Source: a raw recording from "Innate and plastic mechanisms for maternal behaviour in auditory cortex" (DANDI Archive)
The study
The authors imaged calcium in excitatory or inhibitory neurons of the auditory cortex of female mice while playing pure tones, pup distress calls, or calls morphed to be faster or slower. They ask how much of the cortex's sensitivity to pup calls is innate, and how experience with pups and oxytocin shape it.

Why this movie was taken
NV84 (C57BL/6) is a pup-naive virgin never co-housed with pups, a control for hearing calls under the microscope on three consecutive days; this is day 2. Calls with changed intervals between syllables were played; the file label suggests versions of one call, 61f, which the metadata lists as prototypical. Sound times are not stored, so no change can be tied to a call. One grey panel shows in vivo two-photon imaging of a calcium indicator (not named) in excitatory neurons; a cell brightens as calcium rises with firing. Frames are 0.256 s apart; the 59 s clip comes from raw frames 305-538 of 2020. It is a running mean of 3 frames (0.8 s), lightly smoothed, enlarged 1.5-fold, with fixed contrast, and without motion or bleaching correction. Brief events are blurred in time, and the field may shift. Scale is not recorded; the picture may be rotated or mirrored.

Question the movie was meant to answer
Which cells, if any, change in brightness while morphed calls are played, when, and for how long?

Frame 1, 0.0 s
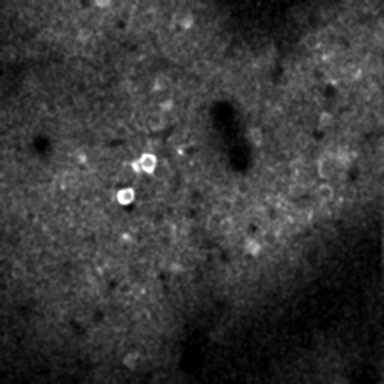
Excitatory neurons of the auditory cortex sit here in a mesh of their own dendrites and axons, in a virgin mouse that has never lived with pups. When such a neuron fires, calcium enters through voltage-gated channels and the indicator brightens; pumps and buffers then clear the calcium, typically over a second or so, depending on the indicator. Changing the intervals between a call's syllables probes whether these cells' responses depend on the call's rhythm, in an animal without maternal experience.

At this moment most of the population looks quiet: many somata are only faint rings or patches barely above the neuropil's diffuse glow. Two neighbouring neurons stand out as bright rings around dimmer centres, as expected when the indicator fills the cytoplasm and is largely kept out of the nucleus. A small bright body touches one of them, perhaps a thick process or part of another cell. One frame cannot separate firing from high resting calcium or strong indicator expression, so these two are not yet responders; only a rise and decay would show activity.

The elongated dark gap between the cells is probably a blood vessel, which carries no indicator. The broad dark margins may be shadows of larger vessels above, or poorly labelled tissue.

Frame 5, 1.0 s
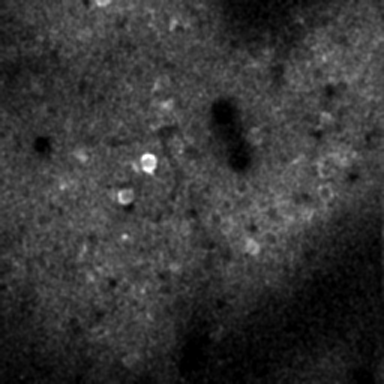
The lower of the two bright neurons is probably clearing calcium after recent firing: its ring falls steadily over the second, fastest in the first half, and ends dim but visible. So much of its earlier brightness was activity rather than strong expression alone, and the firing began before this clip.

Its upper neighbour follows a different course. It brightens until about 0.5 s, when its dim centre partly fills and a short process, probably a dendrite, stands out from its lower edge; both then start to fade. More calcium entry from further spikes would explain this, although a small focus shift could also expose the process and fill the centre. The small body touching it dims throughout, so it is more likely part of another cell than a process of this one.

The two neurons therefore do not rise and fall together, and most other somata stay faint, suggesting sparse activity; whether a call drove it is unknown.

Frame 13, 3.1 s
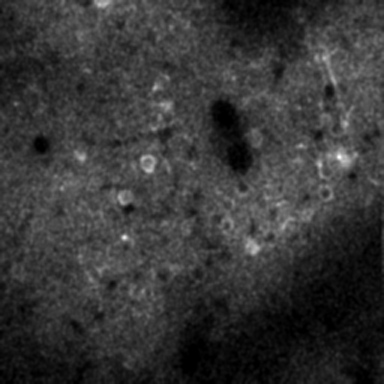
The upper of the two neurons is now clearing its calcium: it fades steadily from about 1 s, fastest before 2 s, to a modest ring with a dark nucleus again. That slow decline fits the end of a firing bout. Its lower neighbour, already dim, falls only a little further, so the left side of the field grows quieter.

New signal then arises far away, beyond the vessel. From about 2.8 s a thin straight process, probably a dendrite, appears, and by 3.1 s a forked fragment and a compact bright patch beside a ring-shaped soma have joined it. They lie roughly in line, so they may be parts of one neuron whose spikes raised calcium throughout its dendrites. However, a nearby triangular soma becomes a faint ring as several other rings sharpen, which suggests a small focus shift that could also expose these structures. The patch brightens most, making local calcium entry plausible; its decay in place would support that.

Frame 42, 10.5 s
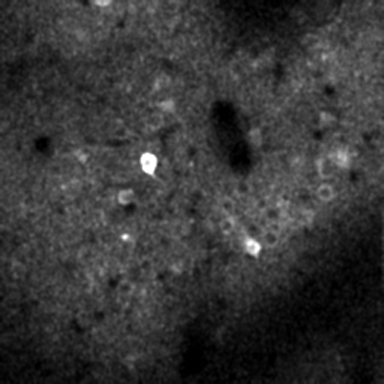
The small body below the left pair is the most active structure for most of this stretch, and two excitatory neurons then fire strongly at its end. The small body loads calcium in three surges, near 3.8, 6.4 and 8.7 s, and at the last it is saturated with a dimmer, rounder region beside its core. It is therefore more likely the edge of a soma, or a thick dendrite joining one, than a thin process. A soma between the pair and the dark margin also brightens briefly near 6.1 s, probably from a few spikes.

The upper neuron of the left pair finishes clearing its calcium and is barely above the neuropil by about 5.6 s. It flares from 9.7 s and is nearly saturated by 10.0 s, and the process at its lower edge lights up too, as expected if spikes raise calcium in a dendrite as well as the soma. A soma near the dark margin beyond the vessel follows at about 10.5 s, with a faint process leading toward the vessel. The lower neuron of the pair stays steady, so focus is an unlikely cause. The near-coincidence may reflect shared input, perhaps sound or ongoing cortical activity, or chance.

The straight and forked processes fade by 4.4 s but light up again at 8.4 s, just as the patch beside them peaks. This repeat favours one neuron whose dendrites and patch load together, although the patch clears more slowly.

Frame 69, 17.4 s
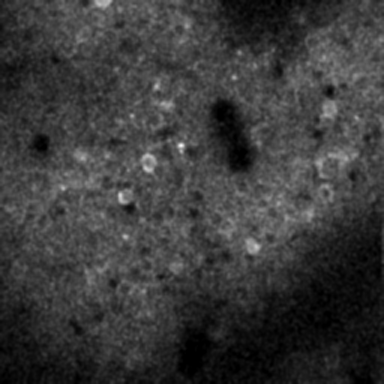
The upper neuron of the left pair is firing in repeated bouts, clearing calcium between them. Its strong signal drops steeply by 11.8 s and is dim by about 13.3 s, then it brightens again near 14.0 s and 16.6 s, with its dimmest phase at about 15.9 s. Both later rises are weaker than the first, probably because fewer spikes drive them. Its process reappears clearly at 16.4 s, and neither rise is matched by its lower neighbour, so focus alone is an unlikely cause. Repeated sound could pace these bouts, but so could ongoing cortical activity.

The soma near the dark margin fires a second, smaller bout of its own: its calcium falls from about 11.0 s, rises again to 12.3 s, then returns to its usual level by about 14 s. The small body below the left pair also rises at 12.3 s while the upper neuron is still fading, so these two may share an input that the upper neuron does not.

At the end of this stretch the whole field changes. By 17.4 s the neuropil glows about 7% above its usual level, a soma beyond the vessel brightens and small bright spots appear between the upper neuron and the vessel. The lower neuron brightens only slightly. A rise spread over so much tissue suggests calcium entering many dendrites and axons at once, although a focus change could add to it.

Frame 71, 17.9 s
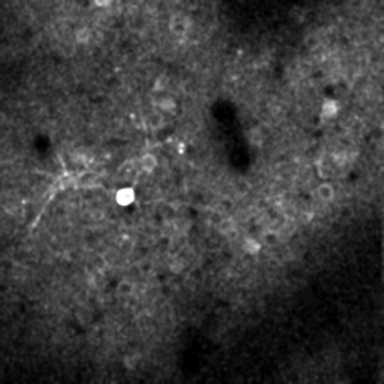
The lower neuron of the left pair has now fired a strong burst on top of a rise in calcium across the whole field. The neuropil had begun to brighten by 17.2 s and peaks at 17.7 s about 11% above its usual level, nearly everywhere in the labelled tissue. A soma beyond the vessel rises with it and is a full disc by 17.9 s. The lower neuron follows slightly later: its dim ring becomes brilliant by 17.7 s and its centre fills by 17.9 s, probably with glow from cytoplasm above and below the nucleus. A focus change would make some structures brighter and others dimmer, so broadly shared input to many dendrites and axons is the likelier cause, whether driven by sound or by ongoing cortical activity. In visual cortex, neuropil calcium pools many axons and dendrites and fluctuates coherently over at least 200 µm (PMC5519560).

Fine processes light up in the same half second: a spray of branches on the side away from the vessel, one apparently reaching the soma, and a fork past the upper neuron. They may be this cell's dendrites, with calcium entering as spikes travel back into them. The spray converges away from the soma, though, so a second, out-of-plane neuron could own it.

The upper neuron dims meanwhile, so even in this widespread event the two stay separate.

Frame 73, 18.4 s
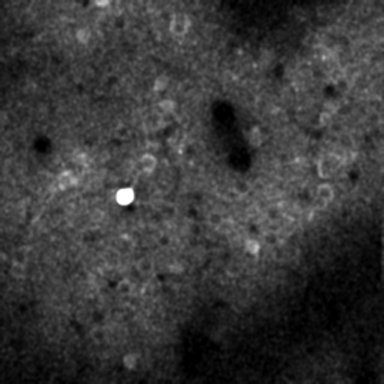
The lower neuron of the left pair is holding high calcium while the field-wide rise around it subsides. Its last dim spot fills in and the soma stays brilliant throughout, either because it is still firing or because clearance lags behind the burst; the display is saturated there, so a further rise or an early decline would be hidden.

The rest of the field behaves differently. The neuropil falls from about 10% to 3% above its usual level in half a second. Over the same time the soma beyond the vessel shrinks from a filled disc to a small faint ring, and the spray and fork, still visible at 18.2 s, mostly vanish by 18.4 s, leaving a small patch and a faint long branch. Brief, widely shared calcium entry followed by quick clearance fits this common time course. Thin processes can also clear faster than somata, as in layer 5 neurons of visual cortex, where calcium signals decay more slowly in the soma than in the dendrites (PMC6974354).

A few rings elsewhere change outline, so a slight focus shift may contribute, but it would not explain why most of the tissue brightens and dims together. The soma beyond the vessel is therefore a probable responder. Who owns the spray remains open.

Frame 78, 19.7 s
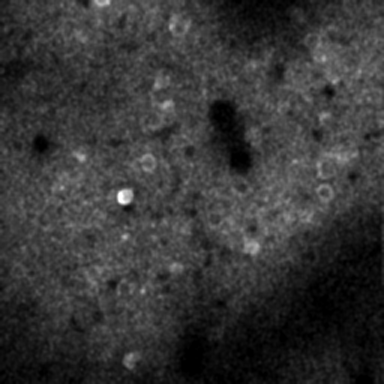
The lower neuron of the left pair is now clearing the calcium from its burst, so firing has probably stopped or slowed sharply. Its soma drops below saturation first on the side toward the vessel, from about 18.7 s, and then its centre dims, leaving a bright rim on the opposite side by 19.7 s. The nucleus, which holds little indicator, is probably starting to show again. The decline is gradual and the cell remains the brightest in the field, as expected if a large calcium load takes seconds to pump out. Saturation hid the peak, so the decay rate cannot be judged yet.

The remnant of the spray also fades, losing its long branch first and then most of its patch. Clearance in active dendrites would explain this, but rings beyond the vessel sharpen meanwhile, so a focus change may contribute and the spray's owner stays uncertain. The upper neuron keeps a modest ring with no new rise, again independent of its neighbour.

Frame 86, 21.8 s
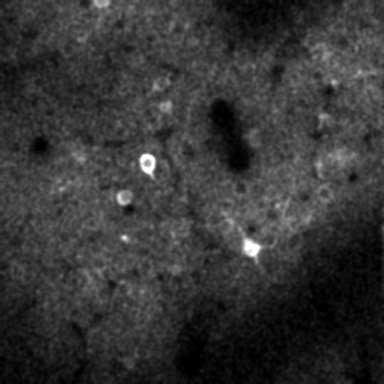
The upper neuron of the left pair and the soma near the dark margin have fired almost together again, as at 10.5 s. This time the margin soma leads: it stays faint through 21.2 s, then is brilliant by 21.5 s with short processes on both sides, one pointing toward the vessel as before. The upper neuron is still a dim ring at 21.5 s and flares only by 21.8 s, relighting its process while its nucleus stays dark. At 10.5 s the order was the other way round, with the upper neuron starting about 0.8 s earlier, so neither cell simply drives the other. Spikes probably raised calcium in both somata and their nearby dendrites. A few other somata fade, suggesting a slight movement, but this cannot easily explain two such large, staggered rises.

This pairing recurs after about 11 s, so the 10.5 s event was not a one-off, and shared input becomes more plausible, though two coincidences could still be chance and the upper neuron also fires alone.

The lower neuron takes no part: it keeps clearing its calcium, falling to a modest disc about four seconds after its burst.

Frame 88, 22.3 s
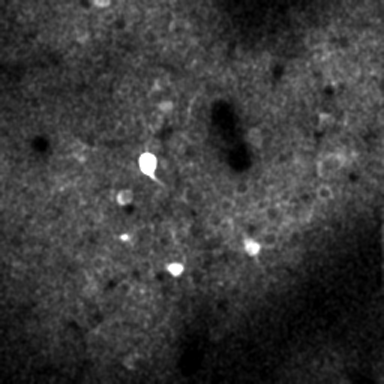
A third excitatory neuron has now joined the near-synchronous firing. Its soma, lying between the left pair and the margin soma but farther from the vessel, is a faint patch at 21.8 s, slightly brighter at 22.0 s, and saturated by 22.3 s. A focus shift alone is unlikely to explain so large a rise in a cell already faintly visible, so heavy calcium entry from a burst is probable. The small body below the left pair brightens from 22.0 s too.

The upper neuron of the left pair goes on loading calcium: its nucleus region fills in by 22.0 s, and its process lights up farther from the soma. The margin soma, which led, starts to decline. Its process toward the vessel is clearest at 22.0 s, then largely fades by 22.3 s while the soma stays bright, as expected if thin dendrites clear calcium faster.

The neuropil around these cells also rises, to about 5% above its usual level by 22.3 s, roughly half the rise at 17.7 s. Four structures and the surrounding processes loading within about a second strengthen the case for shared input, sound-driven or spontaneous. The lower neuron still takes no part, so recruitment is selective.

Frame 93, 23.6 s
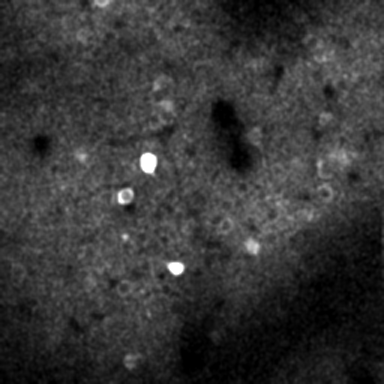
Two of the co-active excitatory neurons still hold a heavy calcium load, while the margin soma, which rose first, is clearing its own. The upper neuron of the left pair and the third neuron stay saturated throughout, so continued firing cannot be told from slow clearance. The margin soma falls gradually to a modest patch still above the neuropil, suggesting a smaller load or an earlier end to its firing.

The lower neuron probably joins late and weakly. From 23.0 s its disc becomes a crisp, brighter ring around a darker nucleus, with its rim about half as bright again by 23.6 s. Other rings sharpen too, so a focus shift may add to the change, but when this cell is at rest similar focus changes do not brighten its rim, so a few spikes are the likelier main cause.

The upper neuron's process retracts from view, its far part first, leaving a stub by 23.0 s. Thin dendrites probably clear calcium faster than the soma. The small body below the left pair, bright at 22.3 s with fine extensions through 22.8 s, also dims sharply by 23.0 s. The extensions suggest it carries its own processes.

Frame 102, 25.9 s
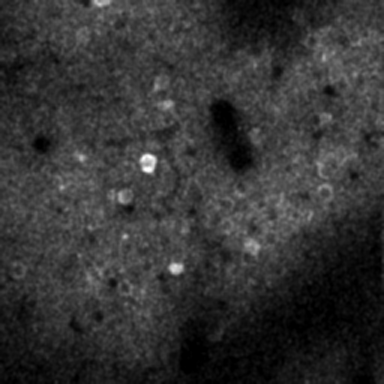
The co-active neurons are now clearing their calcium, so their shared bout has probably ended. The third neuron stays saturated until about 24.1 s, then falls fastest by 25.1 s to a modest bright body. The upper neuron of the left pair clears more slowly: its centre begins to dim at 24.1 s, and by 25.1 s a bright cytoplasmic ring surrounds a greyer nucleus. It was probably the more heavily loaded cell, or fired longer. Both cells then brighten a little at about 25.6 s, the upper neuron more clearly, which could be a few more spikes in each or a small focus change. The margin soma, which led the bout, declines only a little further.

The lower neuron loses its crisp ring by 24.1 s and returns to a dim, even disc, fitting the end of a brief, weak bout. A soma at the far edge below fades at the same time, and a small ring beside the lower neuron appears by 25.6 s, so focus is still drifting and may have sharpened and blurred that ring.

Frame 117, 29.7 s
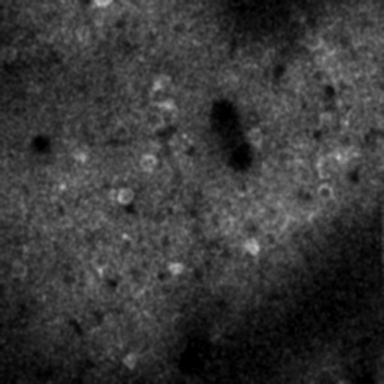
The left pair and the margin soma have returned to a quiet state, while the third neuron probably goes on firing in small bouts. The upper neuron of the left pair finishes clearing its calcium: its bright ring falls steeply by 26.6 s, then slowly to a faint ring with a dark nucleus by about 28.4 s. Firing has therefore probably stopped, and pumps and buffers are removing the remaining load. Its signal outlasted its 21.8 s rise by about five seconds, but saturation hides how much of that was continued firing.

The third neuron dims by 27.1 s, nearly doubles in brightness to a peak at about 28 s, falls close to baseline by 29.2 s, and is rising again at 29.7 s. The lower neuron alternates between a blurred patch and a crisper ring, and the far-edge soma lost earlier reappears by 28.4 s, so focus is drifting. Yet the third neuron barely varied while it was at rest earlier in the clip, so a few spikes explain its two rises better than focus does. The margin soma stays modestly bright, perhaps reflecting its baseline expression or resting calcium.

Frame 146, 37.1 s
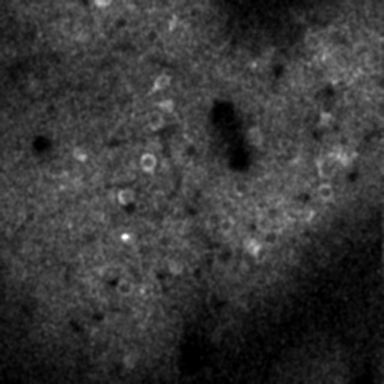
The upper neuron of the left pair has fired another, smaller bout, and two other structures fire together at its end. Its ring is faint at 31.0 s, begins to brighten at 32.0 s and is brightest near 33.4 s with a stub of its process, then falls sharply by 34.6 s. Its nucleus stays darker than the rim, so the calcium load was probably lighter than at 21.8 s. The lower neuron takes no clear part.

The small body below the pair saturates at 33.5 s and the margin soma flares at 33.8 s, with a short process; they peak near 34.0 and 34.3 s and fade by about 35.3 s. Both start about 1.5 s after the upper neuron, so they are more tightly tied to each other than to it. The upper neuron again precedes the margin soma, as at 10.5 s but not at 21.8 s, which weakens the case for one tightly timed shared input. The small body rises again without the margin soma near 36.7 s, so the tie is not fixed.

Beyond the vessel, the straight and forked processes and their patch light up together at 30.2 s for the third time, supporting the idea that they belong to one neuron. The tissue slides slightly sideways near 31 s, so small changes then are uncertain. The third neuron sinks to a faint ring without joining.

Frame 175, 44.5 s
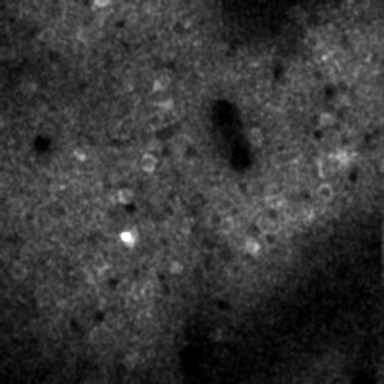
The most active structure is again the small body below the left pair, which loads calcium in repeated bouts. It swells to a saturated spot at 39.9 s, shrinks back by 42.5 s, then reaches its largest at 43.5 s and is still saturated at 44.5 s. A dimmer, rounder region flanks its bright core, as at 8.7 s, so it is probably the edge of a soma, or a thick dendrite joining one. A thin streak farther below shows at both peaks, perhaps its dendrite, though no connection is visible.

The upper neuron of the left pair fires a bout as strong as the one near 33.4 s: it starts at 39.7 s, within about half a second of the small body, is a bright ring at 40.2 s and has faded by 41.5 s. The small body's larger rise at 43.5 s finds the upper neuron quiet, so the two sometimes coincide but are not locked together. The lower neuron shows no clear event.

Beyond the vessel, the patch beside the ring-shaped soma brightens at 43.3 s with thin processes, mostly gone by 44.5 s. This repeats the earlier joint events, making brief dendritic calcium entry more plausible, although a focus shift could recur too. The patch and the small body rise together here, as they did near 3.5 and 8.5 s, which hints at shared input to cells on opposite sides of the vessel.

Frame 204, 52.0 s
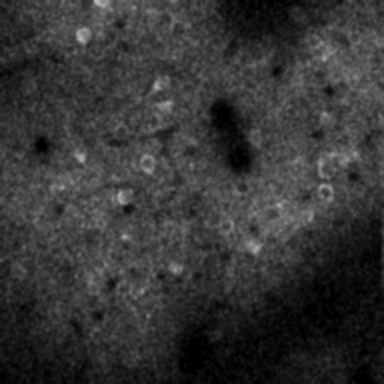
The third neuron and the upper neuron of the left pair have fired close together again, and this time the margin soma shows no clear rise. The third neuron leads: it brightens at 46.1 s and is saturated by 46.6 s, while the upper neuron starts at about 46.7 s and is a bright ring around a dark nucleus by 47.1 s. Near 22 s the upper neuron came first. Repeated pairing makes shared input more plausible, although a partner dropping out and a changing order suggest a variable coalition, and chance remains possible.

The upper neuron clears most of its calcium by 48.1 s, fitting a brief bout. The third falls steeply too, then fires a second, smaller bout, rising from 49.2 s to a peak at 49.7 s before fading by 52.0 s.

That second bout accompanies a new cell. A previously faint soma far beyond the upper neuron, on the same side of the vessel, brightens at 48.9 s with short processes, saturates by 49.2 s, falls to a modest disc by 50.7 s, and begins to brighten again at 52.0 s. The third neuron may therefore share input with different partners at different moments.

The small body below the pair fades progressively to a faint spot by 50.7 s, as its calcium is probably cleared. The lower neuron stays steady.

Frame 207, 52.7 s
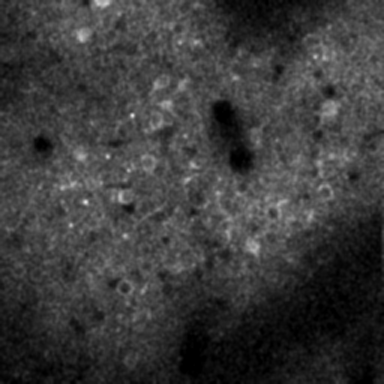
Calcium is rising across most of the field again, as it did at 17.7 s. The neuropil begins to brighten just after 52.2 s and is about 9% above its usual level by 52.7 s, in nearly all the labelled tissue. Small bright spots and thin streaks emerge widely, several roughly in line on the left; they are probably dendrites and axons loading calcium. The soma beyond the vessel swells from a small patch to a full disc, as it did at 17.9 s. Two such events with the same soma taking part suggest strong shared input that reaches many processes but drives few somata to fire hard. Sound could provide it, but so could spontaneous cortical activity.

One firing cell precedes this rise: the soma far beyond the upper neuron, which burst at 49.4 s, brightens again from 52.0 s and peaks by 52.5 s. The upper neuron and lower neuron of the left pair do not join, and the third neuron goes on fading as its calcium clears.

A soma below the pair becomes a crisp ring, and the vessel's middle looks slightly pinched although its ends stay equally dark. Brighter tissue around them could explain both, but a small movement may contribute.

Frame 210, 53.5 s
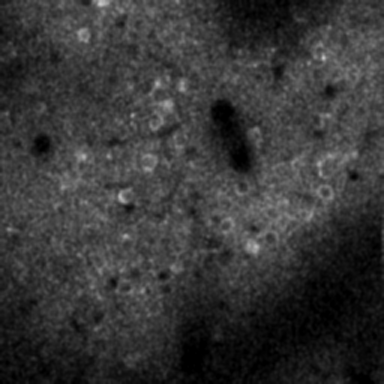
The field-wide calcium rise is now ending, and no excitatory soma begins a strong burst. The neuropil stays about 10% above its usual level until 53.0 s, with the strongest rise, about 17%, in the tissue beyond the upper neuron on its side of the vessel, then falls almost to baseline by 53.5 s. Over the same half second the soma beyond the vessel falls from a full disc to a small fragment, and most bright spots and streaks in the neuropil disappear. The whole event lasts little more than a second, much like the one at 17.7 s. Such a short course fits a brief shared input followed by quick clearance in thin processes.

Somata stand out more clearly as the glow around them fades: the upper neuron of the left pair regains its ring and its lower neighbour becomes a crescent around a darker nucleus. A ring also appears at the vessel's near end, and the vessel's middle darkens again, so a small return movement may accompany the clearance. The margin soma stays steady, as it did at 17.7 s.

The uneven strength of the rise across the field argues against a simple change in illumination, and its single direction argues against a focus shift as the main cause.

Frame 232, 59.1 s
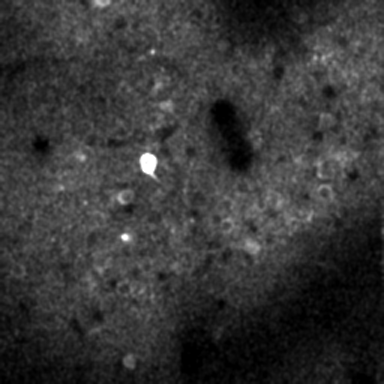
The upper neuron of the left pair has just fired what is probably its strongest bout since 21.8 s. A much smaller rise comes first: its ring brightens at 54.5 s and is dim again by 55.3 s, fitting a few spikes. By 58.1 s the ring and the stub of its process are sharpening, and within the next second soma, nucleus region and process are saturated, as expected if a burst loads soma and dendrite together. Several rings fade and the far-edge soma reappears, so focus drifts again, but that cannot explain so large a rise.

The small body below the pair brightens just afterwards, from 58.9 s. The two also rose close together near 22, 33.5 and 39.8 s, but the small body's largest rises found the upper neuron quiet, so shared input is possible and the coupling loose. The third neuron, margin soma and lower neuron do not join, again suggesting a variable coalition.

A body away from the pair, on the side opposite the vessel, flares from 55.8 s, peaks at 56.1 s and is nearly gone by 57.3 s, probably a brief calcium rise in a soma or process. It lies where the spray of processes converged at 17.9 s, so it may belong to the neuron that owned the spray. The clip ends before the upper neuron's decay.

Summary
When excitatory neurons fire, calcium enters, the indicator brightens, and pumps and buffers clear the load. Here activity was sparse at the level of somata: most stayed near the neuropil's glow while a few fired large bouts.

The upper neuron of the left pair was the most persistent, peaking near 0.5, 10.3, 14.0, 16.6, 22, 33.4, 40.2 and 47.1 s and still saturated at 59.1 s; its process often lit up too, as expected if spikes load a dendrite. The lower neuron was clearing calcium at the start, burst at 17.7 s, faded to a modest disc by 21.8 s and probably fired weakly at 23.0–23.6 s. The margin soma rose near 10.5, 12.3, 21.5 and 33.8 s. The third neuron saturated at 22.3 and 46.6 s, with smaller rises near 6, 28, 30 and 49.7 s. The small body below the pair loaded repeatedly, most strongly near 3.8–9, 34, 40 and 43–45 s, and a soma far beyond the upper neuron burst at 49.4 s and again, less strongly, near 52.4 s.

Twice, at 17.7 and 52.7–53.0 s, the neuropil brightened by about 10% across nearly all the tissue for about a second, with the same soma beyond the vessel filling in each time. Weaker widespread rises came near 4.6 and 22.5 s. Focus drift and small sideways shifts make many faint changes insecure.

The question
Partly. The movie shows which cells changed, when, and roughly for how long; it cannot show that any responded to a morphed call, because sound times are missing. The clearest events are the lower neuron's burst (17.7 s; about four seconds to a modest disc), the near-synchronous event at 21.5–22.3 s (the upper neuron's signal lasted about five seconds, the third neuron's about three, and the margin soma was falling within a second), and the two field-wide rises. The small body's bouts and the upper neuron's burst at 59.1 s are also clear, though the latter's duration is cut off. Saturation, averaging and focus drift make durations approximate and weak responders uncertain.

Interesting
1. The field-wide rises at 17.7 and 52.7 s could be brief shared input to many dendrites and axons, as expected from sound or from spontaneous population activity; in visual cortex neuropil signals pool many processes and are coherent over at least 200 µm (PMC5519560). A same-day recording of this field shows similar rises. Moderate confidence that they are mainly calcium, because almost all the tissue brightened and by different amounts in different places; low confidence about sound. Test: align to sound times, with labelled vessels to exclude axial motion, as others have done (PMC7318612).

2. The upper neuron's partners and their order vary: it leads the margin soma at 10 and 33 s and follows it near 22 s; the third neuron follows it near 22 s and leads it at 46 s; neither joins at 40 or 59 s. This could mean shared input with variable recruitment. Low to moderate confidence: joint rises with the margin soma exceed most time-shifted versions of these traces, those with the third neuron less clearly. The small body and the patch beyond the vessel also tend to rise together. Test: motion-correct the full recording and repeat the comparison with time-shuffled traces.

3. A spray and fork of processes appeared with the lower neuron's burst (17.9 s). They could be its dendrites carrying back-propagating calcium, or belong to an out-of-plane neuron: the spray converges on a spot that flared alone at 56.1 s, and in another recording of this field the same soma stays saturated for seconds with only a brief, weak trace of the spray. Low confidence, since the plane may differ slightly. Test: fast volumetric imaging with a calcium-independent label, tracing the processes to their soma.

